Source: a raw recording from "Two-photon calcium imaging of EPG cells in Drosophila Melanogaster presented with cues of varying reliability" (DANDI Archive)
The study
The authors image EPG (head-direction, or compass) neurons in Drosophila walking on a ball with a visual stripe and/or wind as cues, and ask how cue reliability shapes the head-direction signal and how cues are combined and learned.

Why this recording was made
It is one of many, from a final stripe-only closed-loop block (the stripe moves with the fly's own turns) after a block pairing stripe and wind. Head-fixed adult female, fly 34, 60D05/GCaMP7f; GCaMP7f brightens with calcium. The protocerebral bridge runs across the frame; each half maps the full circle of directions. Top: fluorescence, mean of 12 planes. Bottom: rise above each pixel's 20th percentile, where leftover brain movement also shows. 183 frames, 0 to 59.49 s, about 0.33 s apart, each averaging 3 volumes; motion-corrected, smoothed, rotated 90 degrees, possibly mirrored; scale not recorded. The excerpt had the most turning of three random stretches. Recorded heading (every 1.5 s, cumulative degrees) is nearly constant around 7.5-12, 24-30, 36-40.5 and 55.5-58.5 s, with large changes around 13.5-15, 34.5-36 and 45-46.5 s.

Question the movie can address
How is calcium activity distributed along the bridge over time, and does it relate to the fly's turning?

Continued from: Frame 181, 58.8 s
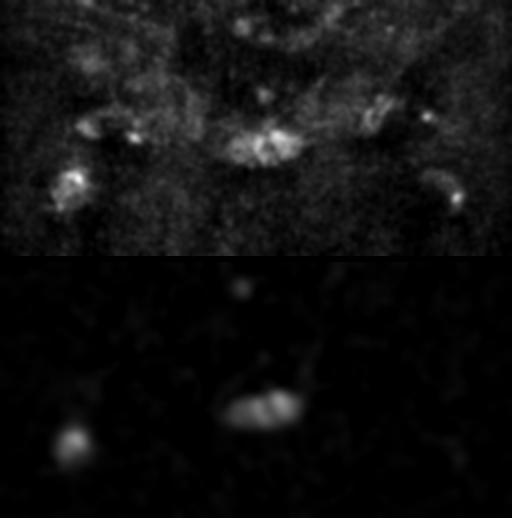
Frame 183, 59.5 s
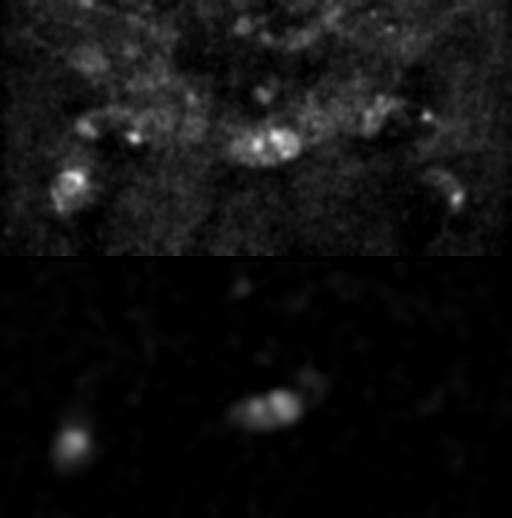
The compass bump ends the movie almost in place, with only a slight drift away from the map's seam. EPG axons at the first half's lateral tip keep the same peak. At the midline, activity thins on the first half's side and concentrates in the second half's medial glomerulus, while its outer neighbour rises faintly by 59.5 s. The lean seen at 58.8 s therefore persists, but it is less than one glomerulus, and the first half's copy shows no clear matching shift. It could be small integration drift, the start of a turn or outer-flank flicker like that at 26.5 s; heading is 56 degrees at 58.5 s and is not sampled after that.

Across the movie the two copies move together, and the bump follows recorded heading in both directions, including the 360-degree wrap. With a delay of about 0.4 to 0.5 s, half the heading samples lie within about 15 degrees of the bump, well under one glomerulus. The main departures are the drift from 8.5 to 11.1 s and the lag in the turn after 45 s. This supports a ring attractor that turning probably drives through PEN neurons, although a record of heading alone cannot separate that drive from the stripe's pull.

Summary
EPG neurons represent heading as one patch of activity on the ellipsoid-body ring, which their axons copy into both halves of the bridge. From other work, recurrent excitation and broad inhibition keep a single bump, PEN neurons rotate it during turns, and stripe input anchors it. Here the two copies travelled together, leaving one end of each half and re-entering at the other. The bump crossed the map's seam by 7.2 s as the fly turned, drifted back from 8.5 to 11.1 s without a turn, then followed a turn out and a larger turn back, reaching mid-bridge at 18.6 s. It returned and held dimly near the seam from 25.2 to 30.1 s. It swept away around 35 s and held a different position from 36 to about 42.8 s. It reached the seam at 44.1 s, reversed at 45.1 s as the fly reversed, and made nearly a full circuit by 51.3 s. After another crossing and return it settled about one glomerulus nearer the seam than at 25 to 30 s, matching a heading 38 degrees away, and dimmed.

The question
The distribution is clear: activity forms one bump per half, about half a bridge apart, moving as linked copies (0.0, 18.6 and 46.7 s). It relates closely to heading. After fitting one fixed offset and allowing a delay of about 0.4 to 0.5 s, half of the heading samples lie within about 15 degrees of the bump, and 20 of 21 heading changes above 15 degrees have a bump shift of the same sign. Headings of -197 and 144 degrees, nearly the same direction, bring the bump to the same place (44.5 and 52.5 s). Three departures stand out: the drift at 8.5 to 11.1 s, the delayed, backtracking catch-up at 15 to 18.6 s, and a lag of up to about 95 degrees at 46.5 s. Heading every 1.5 s cannot give an exact delay or gain, and the movie cannot separate PEN-driven shifts from stripe anchoring.

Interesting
1. Bump strength rises with turning but decays slowly. The bump fades during every long hold, with time constants of roughly 5 to 8 s at 23.5 to 28, 36 to 41.6 and 54.3 to 59.5 s, and brightens when turning resumes. Other recordings, from this fly and two others, show the same link between brightness and turning speed. In other work EPG amplitude rises with rotation speed, and dopaminergic ExR2 neurons, active in turns, can raise it (PMC5440168, PMC9729112). The decay is too slow for GCaMP7f, so a lingering arousal, walking or modulatory signal may set gain; moderately sure. Regress amplitude on full-rate forward and turning speed, then silence ExR2.

2. The compass can hold two places at once when strained. During the fast turn after 45 s the bump fell behind, then at 47.4 to 48.7 s old and new positions were active together; at 40.2 s a dimming bump let a weak rival appear about half a turn away in both halves. Loosened inhibition, or stripe input competing with recurrent activity, could explain this; low to moderate confidence, since calcium decay and averaging also broaden the bump. Deconvolve the unaveraged volumes, then perturb Delta7 neurons.

3. The bump drifted about one glomerulus from 8.5 to 11.1 s while heading stayed at 90 degrees, ending about 35 degrees from the position that fits the rest of the movie. A real offset change is likely; its cause is not known. Weak stripe anchoring or an offset altered by the pairing block are possible. Compare full-rate heading and offset across stripe-only blocks before and after wind pairing, or silence ring neurons.

